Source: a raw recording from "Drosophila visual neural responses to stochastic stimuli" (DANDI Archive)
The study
The authors alter ion channel expression in single cell types of the fly motion-detection circuit, to ask how the timing of excitatory and inhibitory inputs to the direction-selective cells T4 (light edges) and T5 (dark edges) relates to their speed tuning. Living flies view visual stimuli while optic lobe neurons are imaged.

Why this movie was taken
It is one of many recordings made to measure the visual responses of cell types with and without such manipulations; it was not selected for its content. This female fly overexpresses the potassium channel slowpoke in Mi1, a medulla neuron that excites T4. Mi1 neurons carry GCaMP6f (brighter when calcium rises). One grayscale fluorescence panel, 195 frames over 0-59.69 s, about 0.31 s apart, each averaging 4 raw frames, so faster changes are blurred. Times assume 13 Hz; the series header says 3 Hz, taken to be an error. It is an excerpt (raw frames 6953-7732 of 10105). The stimulus shown during it is not stored. Frames appear already motion-corrected (black margins or jumps possible), with 1 px smoothing, fixed contrast and no bleaching correction. Horizontal stripes or uniform flicker are probably stray stimulus light. Scale and orientation unknown.

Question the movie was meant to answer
Does calcium fluorescence in these Mi1 neurons change during the visual-stimulus session, and if so where, when and how fast?

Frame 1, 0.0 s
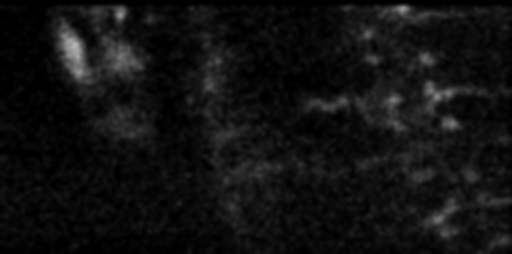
The system is the Mi1 stage of the fly's light-edge motion pathway. From other work, each visual column holds one Mi1, a cholinergic neuron that crosses the medulla: its arbors in outer layers M1 and M5 receive input, much of it from L1, and its terminals in M9/10 excite T4 [PMC5435463, PMC7655108]. L1 hyperpolarizes when light increases and releases less inhibitory glutamate; this and parallel GABAergic pathways [PMC6845231] let Mi1 depolarize to brightening, so voltage-gated calcium channels open and GCaMP6f brightens. Slowpoke is a BK potassium channel opened by depolarization and calcium. Extra copies should repolarize Mi1 sooner, possibly making its signal briefer or smaller, which would alter when excitation reaches T4. The experiment measures calcium in such cells during visual stimulation.

At this moment the labelled Mi1 processes are mostly dim. On one side, thin neurites branch into small swellings, probably arbors and varicosities cut by the optical plane; a faint, diffuse band lies between these and a few compact patches, one elongated and clearly brightest. These may be different medulla layers, but with orientation unknown I cannot assign them. Nor can one frame separate higher calcium from denser membrane, stronger expression or better focus, so this is only the starting reference, not proof of rest.

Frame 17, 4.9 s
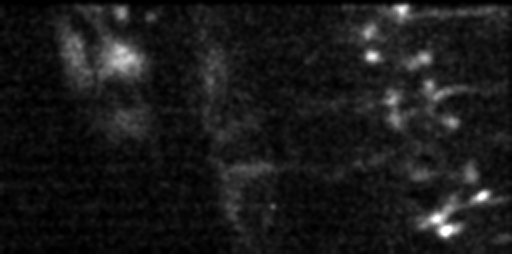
Individual Mi1 processes are changing calcium at different times, as expected if each column reports light from its own small part of visual space. The elongated process brightens between 0.9 and 1.5 s, is still bright at 2.5 s and fades by 4.0 s. A thin neurite near the branched arbors is also clear at 1.5 and 2.5 s, then nearly lost, so the two may share a cell or receptive field. The compact patch beside the elongated one instead brightens from 3.4 to 4.9 s, and between 4.0 and 4.9 s a dim cluster of varicosities becomes the brightest structure.

Neighbours changing in opposite directions on a stable layout argue against a shared gain or focus change, though not against small local shifts in depth. Probably brightening reached different columns in turn, opening calcium channels; the fall likely combines repolarization, which extra slowpoke may hasten, with calcium clearance and GCaMP6f's own decay. Without the stimulus record or control flies, these contributions cannot be separated.

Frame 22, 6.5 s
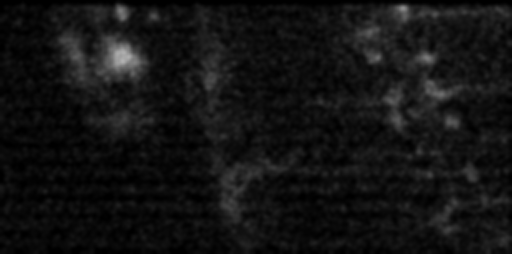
The brightest Mi1 arbor ends its calcium response in this interval. Its varicosities stay bright to 5.2 s, lose most of their signal by 5.5 s and are close to background by 6.2 s. Swellings joined by a visible neurite fall together, so they probably belong to one cell whose voltage is shared along its branches. Light in its receptive field has probably dimmed or its response to brightening has run its course, so calcium channels close and calcium is pumped out or buffered.

The other varicosities nearby fade more gradually, while the compact patch across the faint band stays bright throughout. That persistence argues against bleaching or a shared gain change and suggests a Mi1 process in another column or layer with sustained calcium, though a small depth shift could still dim fine neurites.

The steep fall takes roughly one frame interval, near GCaMP6f's own decay in other work, so it cannot show whether extra slowpoke sped repolarization.

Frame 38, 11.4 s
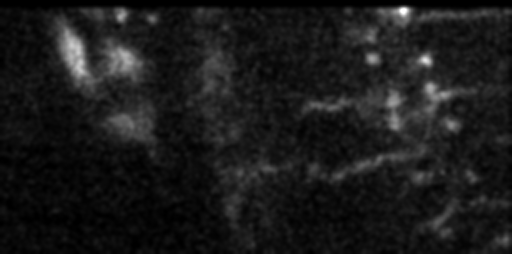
Single Mi1 cells respond in short, repeated calcium transients while neighbours change more slowly. The forked arbor, the same one that responded near 4.9 s, brightens modestly at 7.4 s, dims, rises abruptly at 9.2 s, peaks at 9.5 s as the brightest structure and is dim again by 10.5 s. A nearby swelling follows both rises, so it probably belongs to the same cell. Probably its column saw brightening twice, depolarizing it and opening calcium channels. Each fall takes about a second or less, too close to indicator decay to reveal a slowpoke effect.

Across the faint band, the compact patch fades until about 10 s while the elongated process gains a little calcium, so opposite changes again argue for different columns. By 11.4 s both are brighter, and two thin neurites between band and arbors, barely visible before, become clear. One of them rises with the elongated process, as it did near 1.5-2.5 s, and the other as a second, fainter compact patch brightens, so each pair may be one cell reaching across layers. The forked arbor meanwhile stays near its resting signal and looks thinner, so calcium probably rose in only some cells, with a small depth shift possibly contributing.

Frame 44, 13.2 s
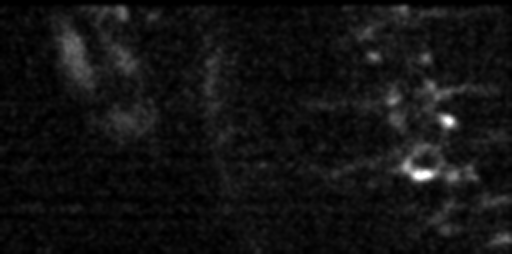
One local Mi1 arbor starts a strong calcium response while much of the surrounding network dims. The swellings arranged around an unlabelled centre are faint through 12.6 s, brighten along one side at 12.9 s and are brighter still at 13.2 s, when more of the ring shows. A separate swelling nearby rises in the same two frames, so it may belong to the same cell, or to a neighbour with similar input. Brightening in their receptive field has probably depolarized them and opened calcium channels. The rise is still under way after about 0.6 s, so extra slowpoke has not prevented a large calcium signal here, though its effect on size cannot be judged without controls.

The thin neurite running toward the ring does not brighten with it: it may belong to another cell, admit less calcium or lie slightly out of focus. Across the band, the compact patches fade from 11.7 s, whereas the elongated process stays bright until 12.6 s, consistent with different cells or inputs.

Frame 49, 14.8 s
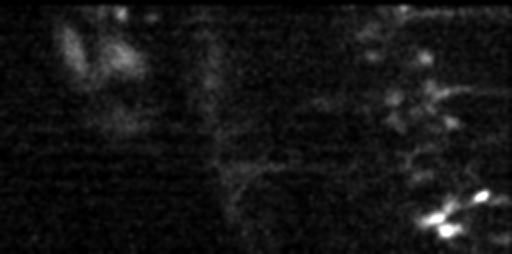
Calcium activity passes from one local Mi1 arbor to its neighbour. The ring of swellings peaks at about 13.2-13.5 s, fades from 13.8 s and is nearly lost by 14.8 s. As it fades, the adjacent branched arbor, the same forked one that flared near 4.9 and 9.5 s, brightens at 14.5 s and is the strongest structure at 14.8 s. Its three main varicosities rise together, suggesting one depolarizing cell whose calcium channels are opening. The two arbors probably serve nearby columns that saw brightening about 1.5 s apart. This fits a moving edge or independent local flicker; but the branched arbor flared three times earlier without the ring, which favours separate local input.

The ring's decline spans about a second, slower than the fall near 5.5 s, so calcium entry probably tapers here rather than stopping abruptly. The separate swelling peaks and fades with the same time course, which strengthens the case for a shared cell.

Across the band, the compact patch beside the elongated process brightens from 13.8 s while the elongated process stays fairly steady. A branching neurite beside the band emerges over the same frames as that patch, so it may be part of the same Mi1, though a slight depth shift could add to this.

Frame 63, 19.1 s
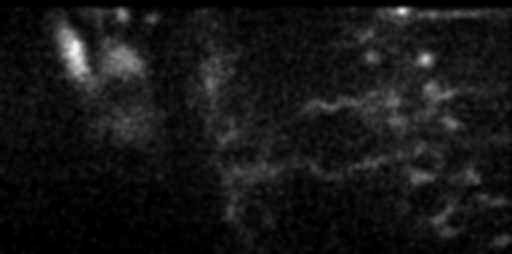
The branched Mi1 arbor ends a brief calcium response, and the activity then shifts to other processes. Its three varicosities lose most of their signal together between 14.8 and 15.4 s and are near background by 16.3 s, supporting one cell whose calcium channels close as it repolarizes. The bright phase lasts about a second, but indicator decay still hides any slowpoke contribution. The arbor brightens weakly again at 18.5 s and is dimmer by 19.1 s, probably a smaller response to renewed brightening in its column.

As the arbor fades, a pair of varicosities above the ring flashes at 15.7-16.0 s, probably in another column. Across the band, the compact patch peaks at 15.7-16.0 s and declines slowly, while the elongated process stays dim until it brightens sharply between 18.5 and 19.1 s.

At 19.1 s two thin neurites between band and arbors also become clear, one having been faint since 17.5 s. The same pairing with the elongated process occurred at 11.4 s, so they may share cells or input, but a recurring depth shift could also reveal such fine neurites.

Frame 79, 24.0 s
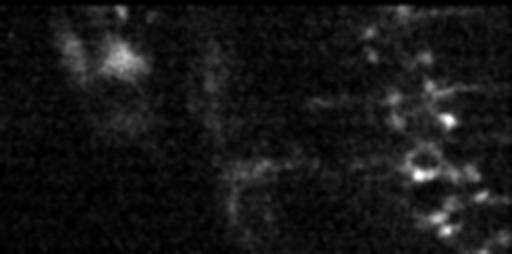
Two neighbouring Mi1 arbors respond again, now with the branched arbor ahead of the ring. The branched arbor brightens at 19.7-20.0 s, fades by 20.6 s, flares far more strongly at 22.5 s and loses about two thirds of that signal by 23.1 s, then flares again at 23.4 s and is partly bright at 24.0 s. Its varicosities rise together each time, again fitting one depolarizing cell. The ring of swellings, faint at 22.5 s, starts rising at 23.1-23.4 s, alongside that second flare, and is strong by 24.0 s. The ring led near 13-15 s, so an edge repeating one direction explains this poorly; independent local flicker or changing motion is more likely.

The separate swelling brightens with the ring a second time, strengthening the case for a shared cell or input. The thin neurite running toward the ring again stays faint.

Across the band, the elongated process stays fairly bright, recovers to a second peak at 22.2 s and then drops to near rest by 24.0 s, while the compact patch rises to about 21.5 s and remains bright. The thin neurite farther from the ring rises and fades with the elongated process, supporting that pairing, although depth shifts remain possible.

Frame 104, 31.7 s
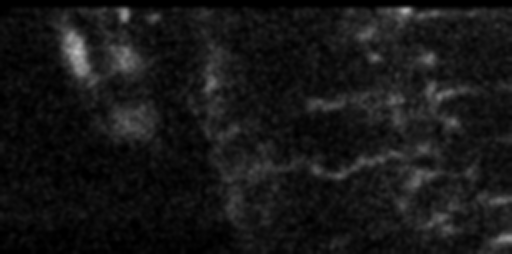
The strong Mi1 arbor responses end, and activity returns across the band. The ring and separate swelling peak together at about 24.6 s, stay bright to 25.2 s and are near background or weak by 26.5 s, so calcium entry probably stops as their columns' response to brightening ends. The branched arbor falls with them but flares again at 27.4 s without the ring, fitting separate cells with local input, and once more at 28.6-28.9 s. From about 28.3 to 29.5 s only one side of the ring brightens clearly, and the separate swelling rises only weakly with it. The ring's outline is also altered then, so a depth shift may explain this mismatch as well as separate cells would.

The compact patch beside the elongated process declines while the elongated process gains calcium from about 29 s to 31.7 s, a slow rise that may reflect repeated or sustained drive. The upper thin neurite rises with it for a further time, which supports one cell or shared input. The neurite running toward the ring was also visible at 26.5 s, when the elongated process was dim, and now strengthens as the second compact patch brightens from about 30 s, so it is more likely paired with that patch.

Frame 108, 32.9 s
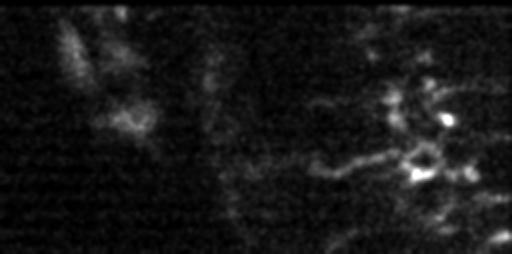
Two neighbouring Mi1 arbors start calcium responses almost together, but one ends while the other persists. The ring and the branched arbor both brighten at 32.0-32.3 s; the branched arbor is already fading at 32.6 s and weak by 32.9 s, while the ring stays bright. Earlier these arbors responded in sequence, in either order, so this near-coincidence again suits local flicker or changing motion better than one repeated edge. Probably brightening reached both columns, but drive to the branched arbor ended sooner.

The separate swelling climbs with the ring from 32.0 s, as it did near 13 and 24 s, so a shared cell or shared input is now well supported. A different swelling beside the ring, on the side of the branched arbor, joins only at 32.6-32.9 s and may belong to a later column.

The thin neurite now stays clear and appears to join the ring, but it brightens slowly and steadily, together with the second compact patch across the band, instead of jumping with the ring. It may therefore belong to the cell that ends in that patch and pass through or alongside the ring. The upper thin neurite fades with the elongated process, supporting their pairing, though depth may contribute.

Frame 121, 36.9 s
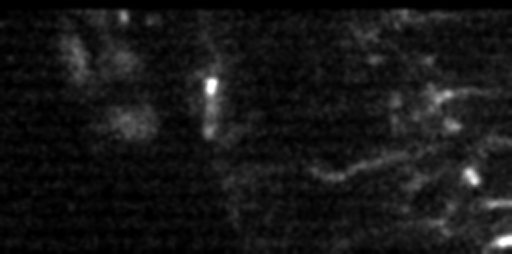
A Mi1 process within the previously faint, diffuse band shows its first strong signal, while several earlier responses end. A short segment with two swellings, at most a dim spot through 36.3 s, begins to brighten at 36.6 s and is bright by 36.9 s. It probably belongs to one cell whose column has just seen brightening and whose calcium channels have opened. No partner arbor clearly rises with it, perhaps because the rest of that cell lies outside the plane. The second compact patch and the neurite entering the ring, both bright since about 33 s, dim together at the same time, again behaving like one cell; the tissue also shifts slightly, so movement in depth may contribute.

Before this, the ring loses about two thirds of its signal by 34.2 s, recovers partly at 34.5-35.4 s and is faint by 36.3 s, as its calcium entry probably tapers. The branched arbor flares strongly at 34.8-35.1 s against only that modest ring recovery and is much weaker by 35.7 s, again fitting local, column-specific drive. The separate swelling recovers and dims much as the ring does. The swelling beside the ring, which joined only at 32.9 s, instead stays bright through 36.9 s, so it is probably another cell with longer drive.

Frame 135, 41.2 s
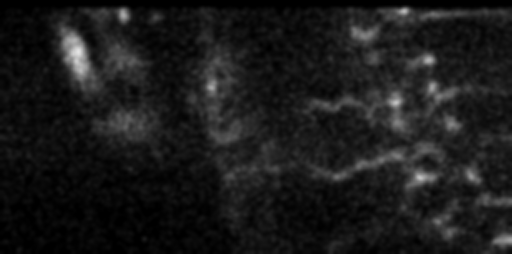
The Mi1 process in the faint band ends its response slowly, and activity returns to the neighbouring arbors and then across the band. The band segment is brightest near 37.2-37.5 s, declines through 39.1 s and is a dim spot by 40.6 s. This takes longer than indicator decay usually does, so calcium entry probably tapers, or clearance is slower there.

The swelling beside the ring, bright at 36.9 s, is nearly lost by 38.5 s. The branched arbor brightens at 39.1 s and is weakening at 39.7 s, when the ring peaks on one side and the separate swelling rises with it. This again fits separate columns receiving brightening at different times. The thin neurite now runs visibly into the ring, yet its signal recovers gradually from 38.5 s, in step with the second compact patch, and does not peak with the ring. Contact with the ring in this plane therefore does not show that they are one cell.

The elongated process brightens from 39.7 to 41.2 s, and the upper thin neurite emerges with it again. This supports shared input or one cell, though a depth shift could contribute.

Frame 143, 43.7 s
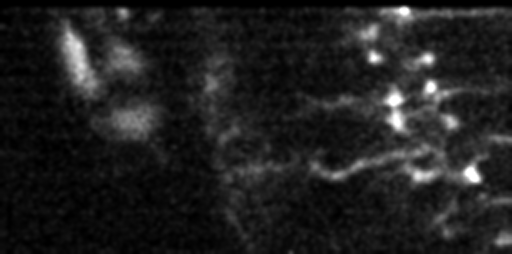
Several Mi1 arbors now raise calcium together, a broader response than the column-by-column flares seen earlier. First, the branched arbor flares at 41.5 s and is weak by 42.2 s. Nearly all the varicosities, and the elongated process, are dim by 42.5 s. At 42.8 s the swellings along the upper neurites, one side of the ring with its separate swelling, and the swelling beside the ring all brighten, and several are much brighter by 43.4-43.7 s. Probably brightening covered many columns at once, depolarizing these cells together. Faint stripes from 42.8 s may be stray stimulus light, but that cannot account for such local gains.

The branched arbor does not join, arguing against a simple gain change, though depth may contribute. The swelling beside the ring more than triples its signal, whereas the ring and separate swelling rise only to their usual flare level or below, which fits different cells.

Across the band, the elongated process and both compact patches strengthen together by 43.7 s, so their earlier opposition is not fixed. The upper thin neurite recovers with the elongated process, to about its level at 41.2 s, and the neurite entering the ring gains modestly with the second compact patch.

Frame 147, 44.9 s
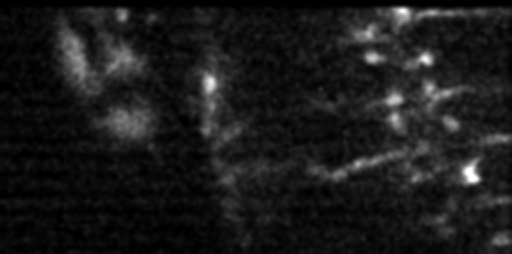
The broad Mi1 response breaks up, with each process ending at its own time. The ring starts first, losing most of its lower side by 44.0-44.3 s, and the separate swelling follows by 44.9 s, while the swelling beside the ring stays bright to 44.9 s, as expected if it belongs to another cell with longer drive. The central varicosities hold steady to 44.6 s, then drop sharply within one frame; the pair above them peaks at 44.6 s and loses about as large a share. Probably the shared drive has ended and calcium channels are closing, though the neurite entering the ring also thins at 44.9 s, so a small depth shift may exaggerate that drop.

Across the band, the elongated process fades more gradually, and the upper thin neurite, which reaches the central varicosities, is faint with both by 44.9 s. This modestly supports one cell spanning these parts.

The band segment does the opposite, brightening at 44.6-44.9 s for a second response, weaker than its first. Its rise starts before the sharp drop, favouring a calcium increase in another column over a depth shift alone.

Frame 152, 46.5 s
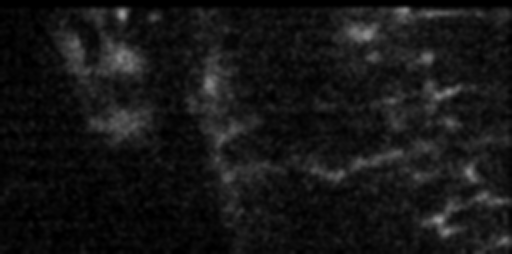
The broad Mi1 response finishes decaying, and a local arbor then responds on its own. The central varicosities continue to fade and are near background by 46.5 s, while the swelling beside the ring stays bright to 45.8 s before losing most of its signal by 46.5 s. Its drive probably outlasts its neighbours', with the final fall again too close to indicator decay to reveal a slowpoke effect.

The branched arbor becomes clear at 46.2 s and is still visible at 46.5 s while most other processes dim. That opposite change favours calcium entry after brightening in its own column over a shared gain change.

The band segment fades gradually, but the branching neurite beside it strengthens to 45.8 s and nearly meets the neurite leading to the ring. The two probably do not form one cell, because the branching neurite peaks with the compact patch beside the elongated process, which brightens at 45.8-46.2 s, while the neurite leading to the ring barely changes. A small depth shift could still expose this near-contact.

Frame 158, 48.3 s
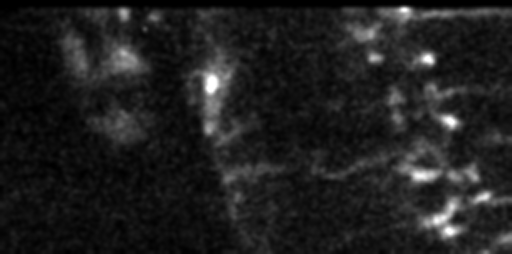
Mi1 calcium goes quiet and then rises in several arbors, a second shared response that recruits a different and smaller set of processes than the one near 43 s. Most arbors fade through 47.4 s, with a weak residual signal in the swelling beside the ring at 46.8-47.1 s. The branched arbor, nearly lost at 47.4 s, becomes the brightest structure in its group within one frame, peaks near 48.0 s and is slightly weaker at 48.3 s. The ring, its separate swelling and the upper varicosities rise only modestly at 47.7 s, dip, then brighten strongly at 48.3 s. Probably brightening reached the branched arbor's column first and these others about half a second later. The central varicosities and the elongated process, strong near 43 s, stay near rest, so this drive was less widespread. The neurite entering the ring changes little, arguing against a shared gain change.

The band segment climbs from 47.7 to 48.3 s, its third response and far stronger than its second, as the compact patch, which peaked at 47.1-47.7 s, fades. Their opposite changes suggest different cells. The branched arbor's fast rise shows that extra slowpoke does not prevent rapid calcium entry, but its effect on timing still needs controls.

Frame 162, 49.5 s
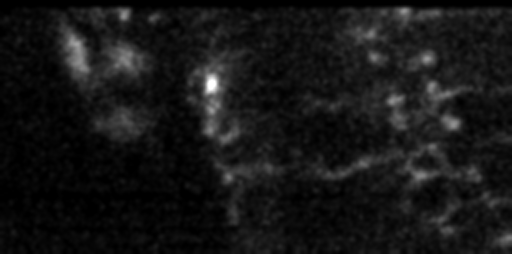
The second shared Mi1 response now decays, with each arbor ending at its own rate. The branched arbor falls first, losing much of its signal by 48.6 s and leaving faint traces by 49.5 s. The ring and its separate swelling decline more gradually, in parallel, and are still visible at 49.5 s. Probably brightening has ended across these columns, and calcium channels close sooner in the branched arbor, which also responded first. The slower declines probably include tapering calcium entry, so they do not isolate a slowpoke effect.

Across the band, the elongated process brightens from 48.6 s, while the band segment stays bright to 49.2 s and then weakens slightly. These differences argue against a shared loss of signal.

The neurite entering the ring stands out more from 48.9 s as the ring fades, and in outline can be followed almost continuously back to the band. Its signal hardly changes, however, so the better view reflects a dimmer ring and perhaps a small depth shift, and does not show that neurite and ring are one Mi1.

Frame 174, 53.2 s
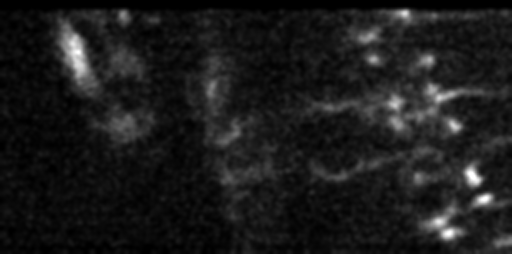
A new, strong Mi1 calcium response begins after a quiet stretch. The branched arbor, including its third varicosity nearest the ring, and the swelling beside the ring are weak at 52.6 s and become the brightest structures by 53.2 s, the swelling one frame ahead, probably because brightening has depolarized their columns and opened calcium channels. The ring, faint since about 50.2 s, barely joins, which again marks the swelling beside it as a different cell. Its input here resembles the branched arbor's, although it has not shared that arbor's earlier brief flares.

The elongated process, upper thin neurite and central varicosities are clear at 50.8 s, weaken by 52.0-52.6 s and recover at 53.2 s. This repeated covariation strengthens the idea of one Mi1 spanning the layers, or of shared input.

The band segment stays bright to 51.7 s and fades by 53.2 s, a slow decline that probably includes tapering calcium entry. The neurite entering the ring stays clear at 52.0 s while the central varicosities dim, arguing against a shared gain change, though depth may contribute.

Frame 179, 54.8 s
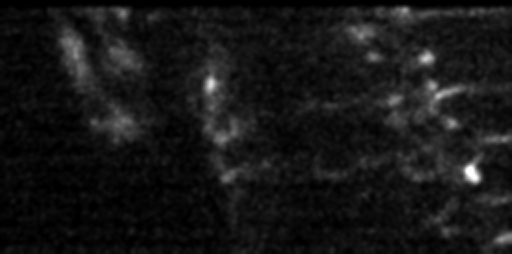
The Mi1 response breaks apart, with neighbouring arbors following separate time courses. All three varicosities of the branched arbor dim together by 53.5 s and are weak by 53.8 s, so their calcium channels probably close as drive to that column ends. The ring and its separate swelling then brighten together at 53.8-54.2 s and the ring is faint by 54.8 s, probably a later, brief response in another column.

The swelling beside the ring stays bright throughout, and a fine process now links it to a neurite leading away from the ring. This is the best evidence so far that it belongs to a different cell from the ring, with longer drive. Such persistence shows that extra slowpoke does not force every response to be brief.

The elongated process, upper thin neurite and central varicosities decline from about 54.2 s, again covarying, while the band segment brightens unevenly from 53.8 s. The neurite entering the ring also fades by 54.8 s, so a slight depth shift may contribute.

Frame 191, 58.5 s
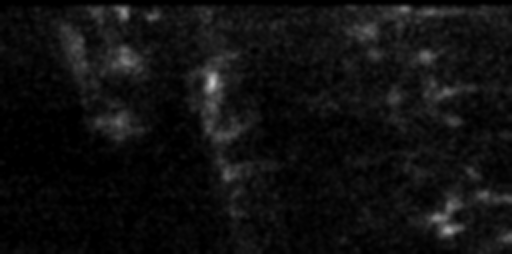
A long Mi1 response ends just as its neighbour's begins. The swelling beside the ring, bright since 52.9 s, weakens from about 56 s, is still clear at 57.2 s and is almost lost by 57.8 s, much as its response from 32.9 to 36.9 s also lasted about four seconds. Its drive probably tapers before calcium channels close. By 57.8 s the branched arbor's three varicosities have brightened strongly together, as expected from one depolarizing cell, and much of that signal is gone by 58.5 s. Their opposite changes argue for different cells and weaken my suggestion that they share similar input. Extra slowpoke thus coexists with both a brief response and one lasting about four seconds.

Across the band, the compact patch and band segment rise to about 56.6-56.9 s and then decline, while the elongated process is already dim by 56.0 s. The upper thin neurite and central varicosities fade with it, again supporting one cell or shared input. The neurite entering the ring also disappears, so depth may contribute.

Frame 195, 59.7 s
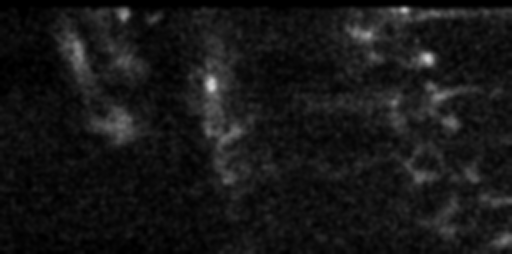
The band segment makes another calcium response as the branched arbor finishes its own. The segment brightens over three frames to a peak at 59.4 s, and the curved neurite beside it rises too, so they may be one Mi1 depolarized by brightening. Both are dimmer by 59.7 s, but the neurite's outline also changes, so a depth shift probably contributes. The branched arbor is weak by 59.1 s, while the ring emerges at 59.4 s and a compact swelling near the forked arbor brightens, again fitting column-specific drive.

By 59.7 s the elongated process, upper thin neurite and central varicosities recover modestly together, further supporting one cell or shared input. The two compact patches diverge, one fading while the other strengthens, so they probably belong to different cells.

The excerpt thus ends with these Mi1 cells still active, with local responses lasting from under a second to several seconds. Whether slowpoke altered their timing needs controls and the stimulus record.

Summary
Each Mi1 serves one visual column. In other work, L1 releases less inhibitory glutamate as light increases and, with parallel GABAergic pathways [PMC6845231], this lets Mi1 depolarize, so calcium enters and its terminals excite T4. Slowpoke, opened by depolarization and calcium, should help repolarize Mi1.

Here, local arbors produced repeated calcium transients while neighbours stayed dim or changed oppositely. Several parts behaved as units: the branched arbor, whose varicosities rose together in about 16 strong flares; the ring with its separate swelling; and the swelling beside the ring, which followed neither. The ring peaked near 13.2-13.5, 24.6 and 32.9 s; the branched arbor flared before, during or after it, and often alone. A broad response came near 43 s, and a narrower shared one near 48 s, led by the branched arbor. The segment in the faint band, nearly silent at first, responded strongly near 37, 48-52 and 56.6 s, and less near 45 s and at the end. Compact patches across the band usually changed more slowly. Probably brightening reached columns at different times. Local activity continued to the end.

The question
The movie clearly answers that calcium fluorescence changes, but only partly explains it. The strongest changes are in the local arbors (9.5, 22.5 and 34.8 s in the branched arbor, 24.6 s in the ring, 44 s in the swelling beside the ring) and the band segment (37 and 49 s), against their dim state at 0.0 s. Rises often take one or two frames, about 0.3-0.6 s. The branched arbor's flares mostly last 0.6-1.2 s at half height, whereas the swelling beside the ring stays up for about 3.4-4.6 s. Opposite changes in neighbours argue against bleaching or shared gain, although depth shifts affect fine neurites. Frame averaging and indicator decay (signal decay rates of 1-5 per second at 20 °C in vitro for GCaMP6 sensors [PMC5138832]) limit the speed estimates. Mi1 recordings from flies with two other manipulations also mix brief and several-second events, so this mixture is not a slowpoke signature. Without stimulus records and unmanipulated controls, neither stimulus dependence nor a slowpoke effect can be established.

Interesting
1. The ring and branched arbor are nearly independent in time (correlation about 0.3 over the minute) and lead each other in either order. They are probably separate columns driven by local flicker or changing motion. Separate control is likely; the stimulus explanation is a guess. Map each arbor's receptive field with the stimulus recorded.

2. Calcium duration differs among processes: the branched arbor's flares last about a second, while the swelling beside the ring and the band segment can stay bright for seconds. Drive, calcium clearance or slowpoke level may differ between cells or compartments. I am confident of the difference, not the cause. Flash all columns equally, image voltage and calcium in single labelled Mi1 cells, and compare controls.

3. Fine neurites pair with patches across the band: the upper thin neurite follows the elongated process (correlation 0.94), the neurite entering the ring follows the second compact patch (0.87, against 0.58 with the ring), and the branching neurite beside the band follows the other patch (0.62). Each pair may be one Mi1 spanning layers, so the neurite entering the ring probably belongs to a different cell from the ring's brief flares, though calcium kept local within one cell could look similar. Confidence is fairly high for the first two pairings, moderate for the cell identity. Test with sparse multicolour labelling and fast volume imaging.

